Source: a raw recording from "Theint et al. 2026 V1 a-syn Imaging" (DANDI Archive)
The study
Lewy body dementias involve alpha-synuclein aggregates in cortical neurons and impaired visual perception. The authors inject primary visual cortex (V1) of Thy1-jRGECO1a mice with alpha-synuclein pre-formed fibrils, which seed aggregates, or a control solution, and image the awake mice through a cranial window over the following months.

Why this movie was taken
It is one of many sessions collected to compare spontaneous and visually evoked activity. Awake head-fixed mouse 901, upper layers of V1, 3 months after injection; the file does not say which injection. Two-photon imaging of jRGECO1a, a red calcium indicator that brightens in firing neurons and their processes; aggregates are not reported. Left: fluorescence. Right: dF/F over each pixel's 30th percentile in this clip, black 0% to white +69%, smoothed; its faint flickering grain is photon noise. By protocol, gratings in one of 8 directions were shown to the opposite eye for 1 s, then 3 s gray; onsets and directions are not in the file. The clip is 600 of 1500 raw frames (10 Hz), 4 averaged per frame (0.4 s), 0 to 59.6 s, rigidly aligned; motion in depth remains and bleaching is uncorrected. Pixels 1.1 µm. It was not chosen for its content and may be uneventful.

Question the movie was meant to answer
Which cells or processes in this field change in fluorescence during grating presentation, when, and how strongly?

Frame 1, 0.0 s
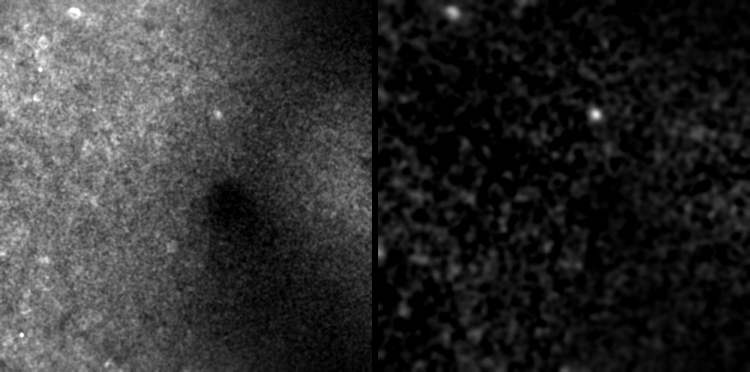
This field holds excitatory neurons in the upper layers of mouse V1, mostly pyramidal cells in Thy1 lines, embedded in a felt of dendrites and axons. When a neuron fires, calcium enters through voltage-gated channels and binds jRGECO1a, which brightens within tens of milliseconds and fades over several hundred, so each 0.4 s frame pools spikes rather than resolving them. In mouse V1, many such cells prefer particular grating directions, and running and arousal also change their firing. The experiment asks whether seeded alpha-synuclein alters this activity; neither the aggregates nor this animal's injection is identified here.

At the start, activity is sparse. Two structures stand well above their own baselines: a ring-like soma near the field's upper edge, its dim centre fitting a nucleus that excludes the indicator, and a smaller compact body beside the dark zone, either a small soma cut by the focal plane or a process. Both probably fired just before or during this frame, though a grating cannot be credited without onset times. Several other bright somata and puncta show no matching rise, so their brightness alone does not mean firing. The neuropil, including the close-up region, shows only noise-level grain. The dark zone is probably the shadow of an overlying vessel, which weakens detection there.

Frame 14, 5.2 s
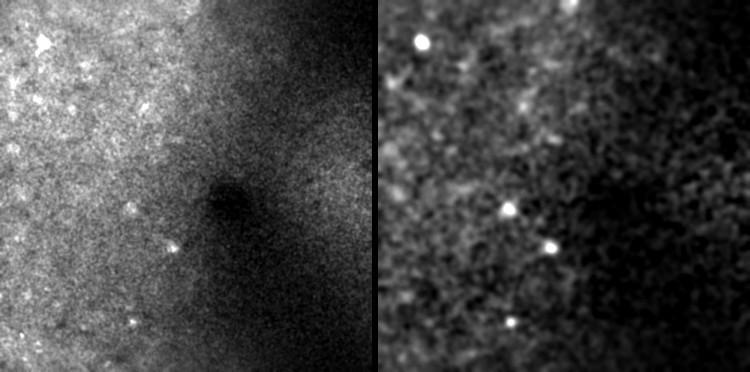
Activity passes through different neurons and then, by 5.2 s, becomes a broader event. Both structures active at the start have largely faded by 0.8 s, consistent with brief firing and clearance of calcium. A ring-like soma left of the shadow reaches the display ceiling at 0.8 s, stays partly raised with smaller rebounds until 3.6 s, is near baseline at 4.0 s, then jumps by about 90% at 4.4 s and stays there, so it probably fired in several bursts. Its neighbour just up and to the left flares at 3.2 s, and a left-edge soma at 3.6 and 4.0 s. A smaller body below rises twice, near 1.6 s and at 5.2 s. These gaps of roughly 4 s fit the stimulus cycle, but two repeats without onset times cannot establish a visual response. One soma in the upper left peaks at 4.4 and 4.8 s and fades by 5.2 s, as another nearby becomes strongly bright.

The surrounding neuropil now rises too, from about 4% at 4.0 s to 19%, mainly left of the shadow, suggesting shared input to many dendrites and axons. A grating, arousal or running could provide it; movement in depth could also contribute.

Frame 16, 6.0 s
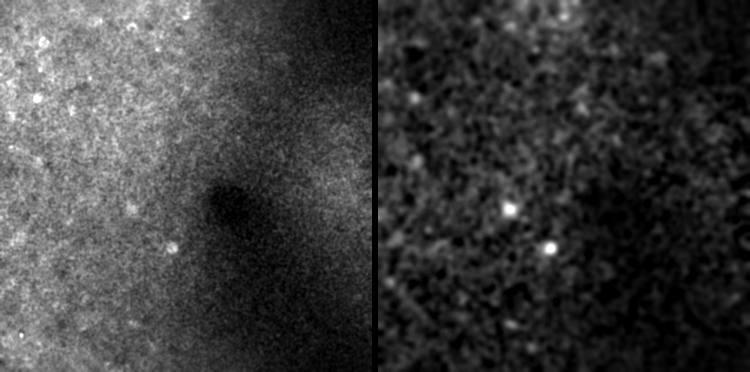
The broad rise is subsiding but not over by 6.0 s, with neuropil at 19, 18 and then 11% above baseline, while two neurons left of the shadow keep their calcium high. The lower one, the ring-like soma that lit up at 0.8 s, has stayed elevated since 4.4 s and the upper one since 5.2 s. Calcium transients in upper-layer V1 cells of Thy1-jRGECO1a mice halve in 110-180 ms (PMC6181368, anaesthetised), so signals held this long suggest repeated spiking rather than one isolated spike. The lower-field punctum fades over two frames.

The upper-left soma dims in steps through 5.6 and 6.0 s, and a soma near the upper edge that began to rise at 5.2 s peaks at 5.6 s and is still clearly raised at 6.0 s. Both decline gradually enough for slowing spikes and calcium clearance. Their ring-like look at 6.0 s fits cytosolic indicator around an unlabelled nucleus once the glare drops, and need not mean a different slice of the cell. The gradual neuropil decline likewise fits waning shared input. The animal may have been aroused, but no behaviour is recorded here.

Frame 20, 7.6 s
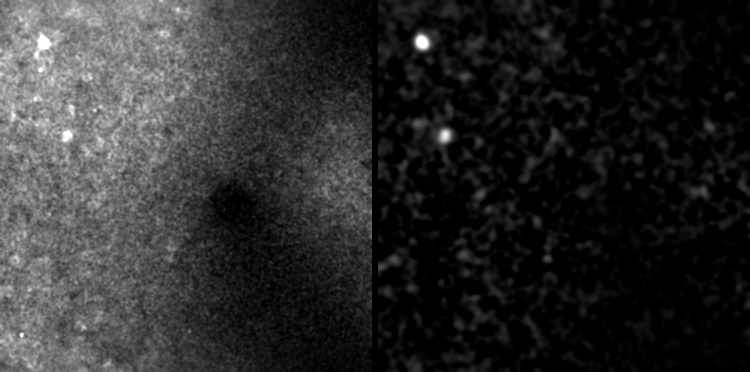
Activity passes from the pair left of the shadow to a different set of neurons. The upper cell of the pair dims stepwise through 6.4 and 6.8 s, as expected when spiking slows and calcium is cleared. The lower stays about 70% up until 6.8 s, then falls to 23% at 7.2 s and 7% at 7.6 s, a course that calcium clearance alone can explain.

At 7.2 s a compact soma left of centre jumps to saturation, along with weaker bodies beside and below it and one across the shadow, while the neuropil rises to about 12%. By 7.6 s only the compact soma remains clearly raised, and an upper-left soma saturates as the neuropil returns to baseline. The persistent soma probably fired strongly; the single-frame companions could be single brief bursts.

At 6.4 s, as at 2.4 s, the dark shadow brightens by about as much as lit tissue does. That small uniform addition is probably stray light from the stimulus screen, and it marks the 4 s cycle. The broad rises at 5.2 and 7.2 s fall 1.2 s before and 0.8 s after it, so they cannot both be the same phase of a grating response.

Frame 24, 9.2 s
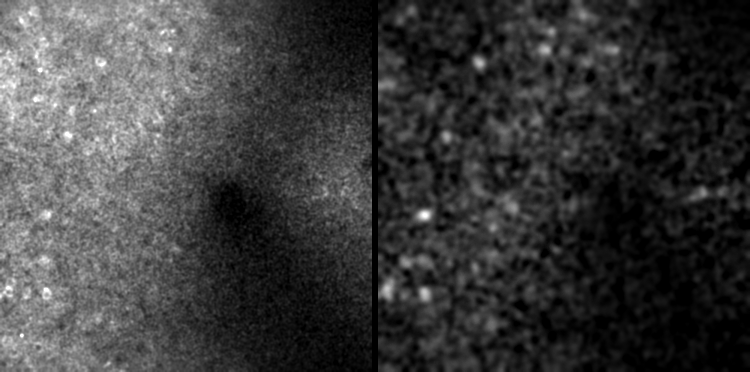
Activity drains out of the last two firing neurons, the field goes quiet, and then a third broad rise begins. The compact soma left of centre is weak by 8.0 s and near baseline by 8.4 s, while the upper-left soma stays saturated until 8.0 s, halves or nearly so by 8.4 s and is lost by 8.8 s. This stepwise fall fits slowing spikes followed by calcium clearance. At 8.4 s the whole field sits about 7% below its baseline and even the small, constantly bright puncta have dimmed, so part of this trough is probably optical rather than neuronal.

From 8.8 s the neuropil brightens, to about 11% at 9.2 s, when a cell at the left stands out, with weaker ones below and above it; the compact soma also rises again. Shared input could recruit dendrites and somata together. The ring-like outlines that sharpen on the left are what indicator-filled cytoplasm around a dark nucleus should look like as calcium enters, so they do not by themselves show a focus shift.

This rise comes 4 s after that at 5.2 s, matching the length of the grating cycle and leaving 7.2 s as the odd one out, but one matching interval cannot establish a visual response.

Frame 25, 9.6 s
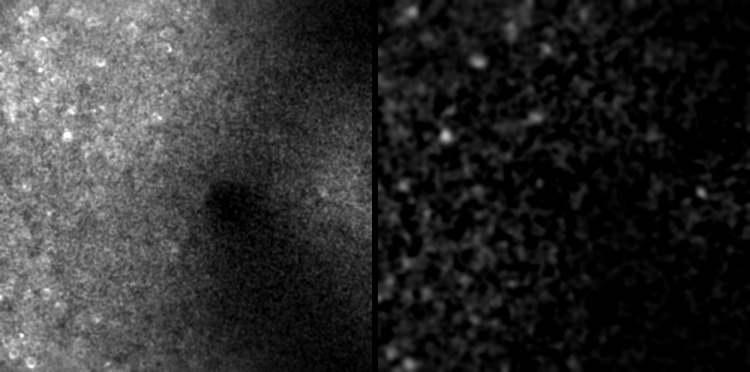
The third broad rise drops within 0.4 s, from about 11 to 4%, leaving only a few neurons with raised calcium. The soma above the left-hand cell is the compact soma that fired at 7.2 s; it becomes slightly brighter and more distinct while the neuropil around it darkens, so it probably fired again and did not simply follow the shared rise. A soma nearer the upper edge stays raised but weaker and broader, and a small body to its lower right appears only now.

The left-hand cell falls from about 70 to 20% in this one step. In upper-layer V1 cells of Thy1-jRGECO1a mice the signal halves in 110-180 ms (PMC6181368), so a 0.4 s frame can clear most of it once spiking stops. Its outline fades with it because the outline is the indicator in its cytoplasm.

Small, constantly bright puncta keep their contrast across the step, which argues against a large depth shift. The neuropil fall is therefore best read as shared activity ending, although its cause, visual or not, is unknown.

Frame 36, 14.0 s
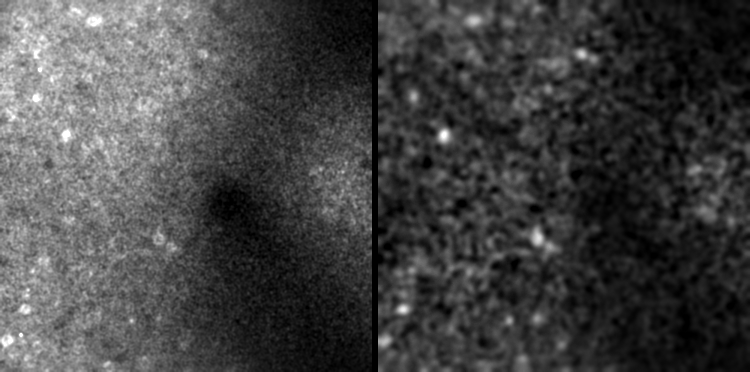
Firing here is brief and scattered, and the best-supported event is in a soma just left of the shadow, the lower cell of the earlier pair. Its calcium is rising by 10.8-11.2 s, strong at 12.0 and 12.4 s and about halved at 12.8 s, a course that fits a burst of spikes followed by clearance. By 14.0 s it is raised again, and a ring-like neighbour beside it is brighter still, so a second cell has probably fired.

The compact soma left of centre that stayed raised at 9.6 s is near baseline by 10.0 s and saturates again at 13.6 and 14.0 s, when most of the field is quieter. A small body across the shadow likewise reappears at 13.2 s after 9.6 s. Such repeats suggest recurring activity of the same cells.

The stray-light pulse returns at 10.4 s, 4 s after the last. The neuropil holds a middling 8 to 10% from 11.6 to 13.2 s, dips to 3% at 13.6 s and rises to about 15% at 14.0 s on both sides of the shadow. There is no fresh rise at 13.2 s, where a 4 s rhythm from 5.2 and 9.2 s predicts one. This weakens that match to the grating cycle; arousal or movement remain plausible.

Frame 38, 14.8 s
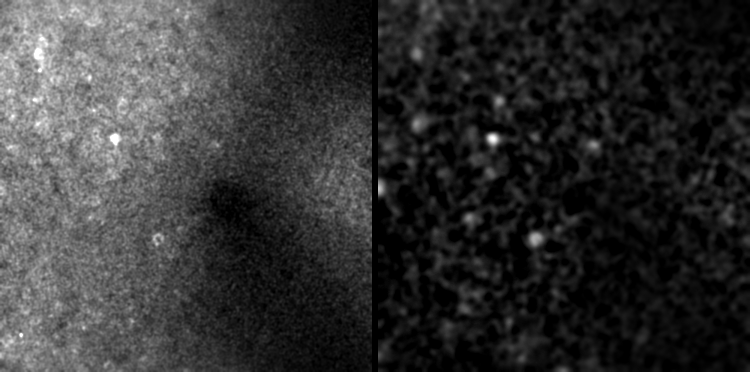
Calcium passes from one set of neurons to another as the shared rise fades. The ring-like neuron left of the shadow peaks at 14.4 s and is weaker by 14.8 s, yet its outline with a dark nucleus remains visible in place, as expected for a brief burst followed by calcium clearance. It peaks with the stray-light pulse, as it had risen just after one at 3.2 s, so it is worth following as a possible grating response. Its lower-right neighbour fades by 14.4 s, and a faint body to its upper right is raised only in that frame.

The compact soma left of centre, saturating since 13.6 s, drops steeply by 14.4 s, while a separate soma to its right rises at 14.4 s and becomes the strongest in the field by 14.8 s, probably through firing. The lower-left cells lose their outlines along with their signal, which calcium clearance from the cytoplasm would also do.

The neuropil falls over two frames, from about 15 to 12 and 5%, compatible with waning shared input; stray light props up the middle frame slightly.

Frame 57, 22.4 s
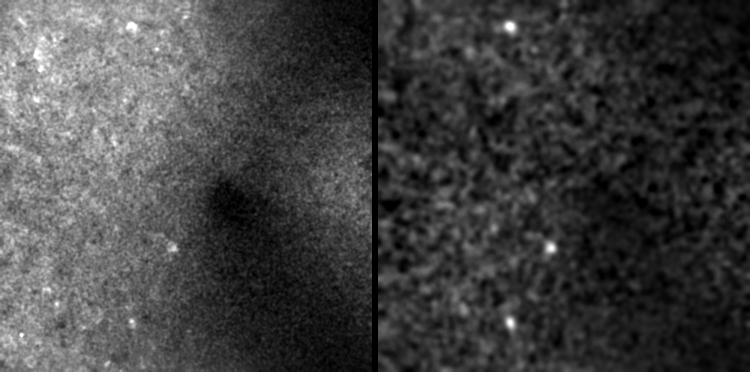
Firing stays sparse, but one neuron dominates at first: the soma right of the compact one stays 50-60% up from 14.4 to 15.6 s, dips, returns at 16.4-16.8 and 17.6 s, and fades, so it probably fires a train of bursts. A soma at the left edge is strongly raised at 16.0-17.2 s, absent at 18.4 s, saturating at 20.0-20.4 s and faint at 21.2 s. The ring-like neuron left of the shadow, back near baseline at 15.6-16.0 s, rises at 17.2 s and again at 18.4 s, the second time with the stray-light pulse. By 22.4 s it is quiet and its lower-right neighbour is bright, probably the soma that fired around 12 s. A soma near the upper edge is raised at 15.2-15.6 s and saturates at 22.4 s.

The lower-field punctum brightens at 15.6, 18.4 and 21.6-22.4 s, so its repeat is not simply every 4 s, although two of these rises include a stray-light pulse.

Neuropil is at its lowest at 19.2 s and low again at 21.2 s, when the 4 s rhythm from 5.2 and 9.2 s predicts a rise, then brightens across the field by 22.4 s, partly from stray light. This further weakens that rhythm as a neural response.

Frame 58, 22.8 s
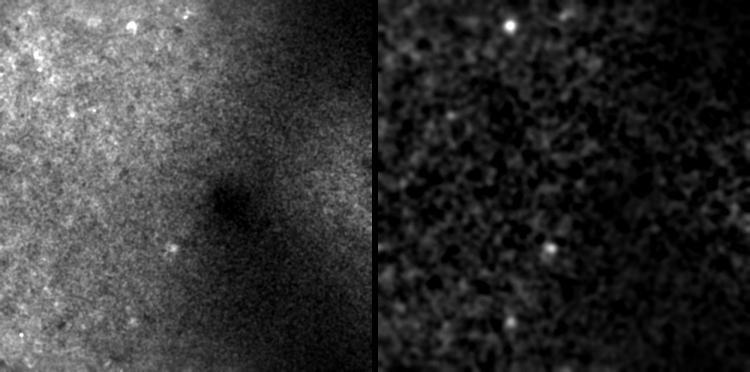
The shared rise ends while two neurons keep their calcium raised, so their activity separates from that of the surrounding neuropil. The soma near the upper edge, already strongly raised at 22.4 s, stays about as bright at 22.8 s, probably because it is still spiking. The soma just left of the shadow stays clearly above baseline but is a little weaker, as expected when firing slows and calcium starts to clear. Both remain in place as the neuropil darkens across the field, so they are unlikely to be simply following the shared signal.

The neuropil falls by about half in 0.4 s, from 13 to 7%. Part of that is the stray-light pulse of 22.4 s ending, and the rest is within reach of calcium clearance. The lower-field punctum dims and the thin process at the left edge fades over the same step, but small constantly bright puncta keep their contrast, so a large depth shift is unlikely. Waning shared input is the simplest reading; whether a grating drove it cannot be told from one event.

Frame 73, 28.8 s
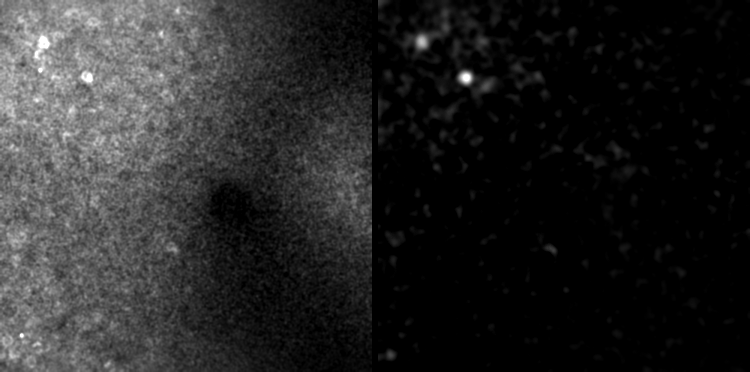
The soma just left of the shadow fires a second, longer burst. Its calcium from the 22.4 s event declines through 23.6 s and is nearly gone by 25.2 s, rises by 25.6 s and is strong from 26.0 to 28.0 s with brief dips. So long a plateau suggests repeated spiking. It then halves to 28.4 s and again or more to 28.8 s, the even decay expected from calcium clearance, leaving a faint crescent. The roughly 4 s gap between bursts fits the grating cycle, but two bursts are weak evidence. Its ring-like neighbour is weakly raised at 27.2 s, again soon after a stray-light pulse.

From 23.6 to 24.8 s the lower-field neuropil brightens while the upper field is dim, and a row of small lower-field bodies, including the earlier punctum, brightens together at 23.6 and 24.0 s. A local patch of activity, or a slight tilt of the tissue, could do this. A pair of bodies at lower left saturates at 25.6 s and is still raised at 26.0 s, compatible with a burst.

At 28.8 s two upper-left somata stand out strongly as the neuropil drops to its lowest of this interval; one of them appears in this frame alone, so firing is likely but brief.

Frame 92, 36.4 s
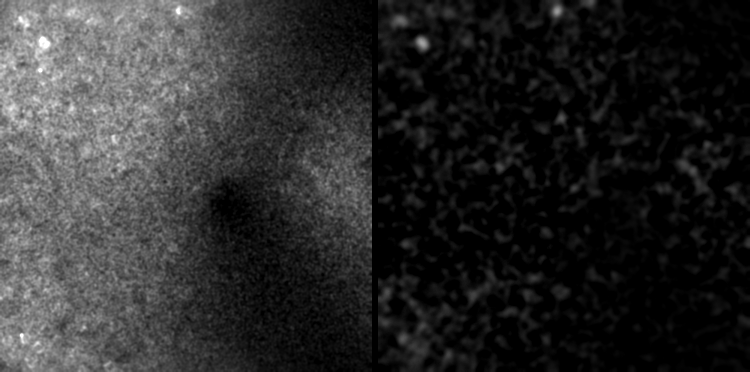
Firing is more scattered here. The brighter of the two upper-left somata is back at baseline by 29.2 s. The soma just left of the shadow, almost lost at 28.8-29.2 s, is clearly raised again from 29.6 s and declines slowly until it is lost at 32.0 s, a weak but sustained rise that probably reflects renewed low-rate spiking. It is faintly raised once more near 34.4 s.

At 32.8 s a soma left of centre stands out moderately as neuropil brightens broadly, then weakens by 33.6 s and is gone by 34.0 s. The strongest event comes at 33.2 s, when the small body beside the dark zone that was raised at 0.0 s reaches the display ceiling for one frame and is halved by the next, so the same cell or process has probably fired again. A small body left of the shadow, above the ring-like neuron and distinct from it, is raised from 34.8 to 36.0 s with its peak at 35.2 s, and a cluster near the shadow's upper end brightens at 35.6 s.

The other upper-left soma fades after 30.0 s, returns weakly at 32.4 s and more strongly by 36.4 s. Renewed firing is plausible, and these unequal gaps do not support a grating response.

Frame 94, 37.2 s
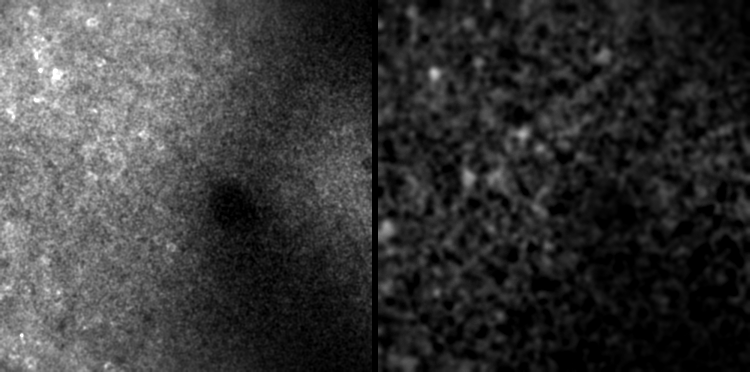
The shared signal dips and then rises across the field, with several cells standing modestly above it. By 36.8 s neuropil is low and both raised somata, in the upper left and near the upper edge, are lost within 0.4 s. That is fast but possible for this indicator, whose signal halves in 110-180 ms in upper-layer V1 cells of Thy1 mice (PMC6181368), so they had probably stopped firing.

By 37.2 s neuropil is about 9% up, mostly left of the shadow. A compact upper-left body below the lost soma, two neighbours left of centre, a cell closer to the shadow and one at the left edge are raised together. Shared input, perhaps with arousal, could recruit them. Their outlines sharpen as they brighten, as calcium entering the cytoplasm around a dark nucleus would do, while small constantly bright puncta change little, so there is no clear sign of a large depth shift.

The timing fits the 4 s rhythm from 5.2 and 9.2 s, but after no fresh rise at 13.2 or 21.2 s this match is weak evidence for a grating response.

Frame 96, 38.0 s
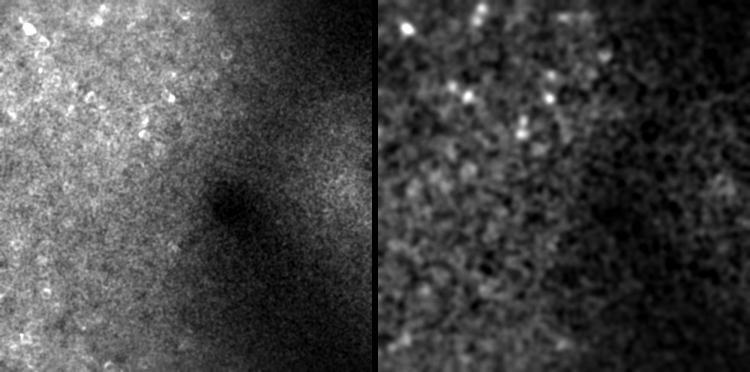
Calcium becomes high in a new group of somata as the neuropil climbs without a break, from about 9% at 37.2 s to 10 and then 17%. By 37.6 s most of the cells raised at 37.2 s are near baseline and their outlines fade with them, as expected when their firing was brief. The cell closer to the shadow is the exception: it stays about 43% up through 37.6 s and reaches 63% by 38.0 s, so it is the best candidate for continued firing.

By 38.0 s an upper-left soma saturates, and several pairs of bodies between there and the shadow rise strongly together with the neuropil. This looks like a synchronous population event, with shared input reaching many dendrites and somata at once; a grating, running or arousal could each provide it. Ring-like outlines sharpen in the same step and the thin process at the left edge shows, but brighter cytoplasm would produce that too. Small constantly bright puncta hold their contrast throughout, so most of these cells probably began firing rather than drifted into focus.

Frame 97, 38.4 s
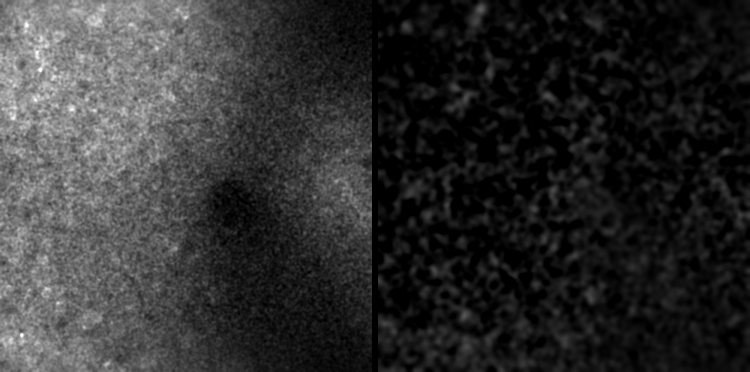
The population event ends abruptly: the raised somata and the surrounding neuropil lose their signal together within 0.4 s, the neuropil falling from about 17 to 2%. In upper-layer V1 cells of Thy1-jRGECO1a mice the signal halves in 110-180 ms (PMC6181368), so one 0.4 s frame spans two to four half-lives and can erase most of it if the cells stop firing together. The saturating upper-left soma and the paired bodies toward the shadow drop almost to baseline, their ring-like outlines fading with the calcium that lit them.

The alternative is tissue leaving the focal plane, but small constantly bright puncta, including those in the upper-left column, stay as sharp as before, which a large depth shift should not allow. The cell closer to the shadow, the best candidate for continued firing, is now only a faint trace, so it stopped with the rest.

The stray-light pulse falls in this same frame, so the event rose and collapsed just before it. One coincidence does not show whether a grating, arousal or an internally generated burst drove it.

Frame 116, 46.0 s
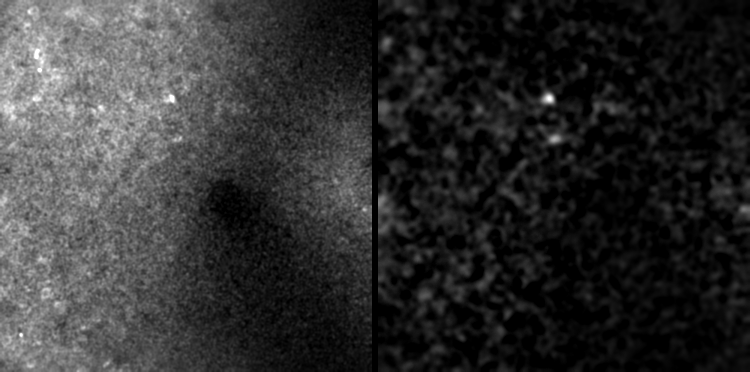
The soma just left of the shadow probably fires again and is the best-supported event here. It is weakly raised at 39.2-40.8 s, quiet by 41.6-42.0 s, strong at 42.4 and 42.8 s, then weak at 43.2 s, faint at 43.6 s and lost by 44.8 s. It stays in place while the surrounding neuropil rises and falls, so spiking followed by calcium clearance fits well. The ring-like body raised at 39.6 s lies up and to its left and is probably its neighbour, again within 1.2 s of a stray-light pulse. A small body above them joins at 42.8 s.

Elsewhere raised cells replace one another: an upper-left soma at 43.6 s, one left of centre at 44.0 s, a lower-left one at 44.8-45.2 s. By 46.0 s, a compact soma above the shadow saturates, with a weaker one below it. The upper one climbs from 44.8 s in steps, hinting at a firing onset.

Neuropil is raised at 39.6 and 42.4 s, the second partly by stray light, and falls about 7% below baseline at 43.6 s, as deep as at 8.4 s, before recovering by 46.0 s. At that trough the constantly bright puncta also dim, so part of it is probably optical. This irregular course does not identify a grating response.

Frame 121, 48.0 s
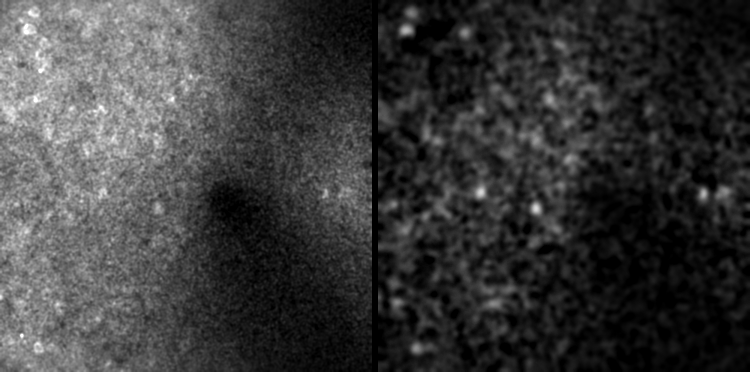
The neuropil goes quiet and then brightens across the field, probably from shared input, while somata are raised only briefly. The compact soma above the shadow drops by 46.4 s, returns in the same place at 46.8 s and is lost by 47.2 s, so it may have fired two short bursts. The soma just left of the shadow, which fired at 42.4 s, is faint at 46.8 s, clearly raised at 47.2 s and largely gone by 47.6 s. A fall of that size in 0.4 s is within reach of calcium clearance in these mice, so a single short burst is plausible.

The neuropil, below baseline at 46.8 and 47.2 s, rises in two steps to about 9% at 48.0 s, which fits building shared input. The row of somata raised at 47.6 s mostly gives way by 48.0 s to others left of the shadow, in the upper left and across the shadow, while the compact soma above the shadow returns weakly. Different cells thus join the rise in turn, though small movements may contribute.

This rise precedes the one a 4 s rhythm from 5.2 and 9.2 s predicts near 49.2 s.

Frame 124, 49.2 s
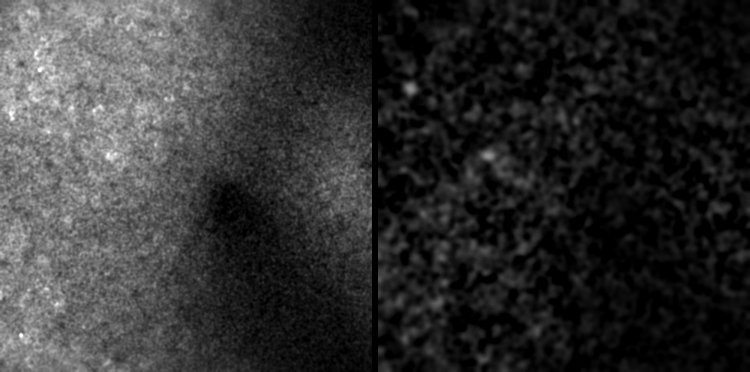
The shared rise winds down in steps, and a few somata fire as it fades. The neuropil, at about 9% at 48.0 s, dims to 6 and 4% and then levels off near 5% at 49.2 s, compatible with waning input and calcium clearance. A soma left of the shadow weakens by steady fractions at 48.4 and 48.8 s before it is lost, as a decaying calcium transient would, while the pair across the shadow vanishes in one step.

Two upper-left somata jump to near saturation at 48.4 s, weaken at 48.8 s and are back near baseline by 49.2 s. The one nearer the centre was already rising at 48.0 s and keeps a faint outline in place before and after, so a brief burst is plausible; the other's body disappears, making focus harder to exclude. Below them, a small body appears at 48.8 s and strengthens slightly by 49.2 s, a possible weak onset.

The neuropil shows no fresh rise at 49.2 s, another miss for the 4 s rhythm from 5.2 and 9.2 s, so no grating response can be identified.

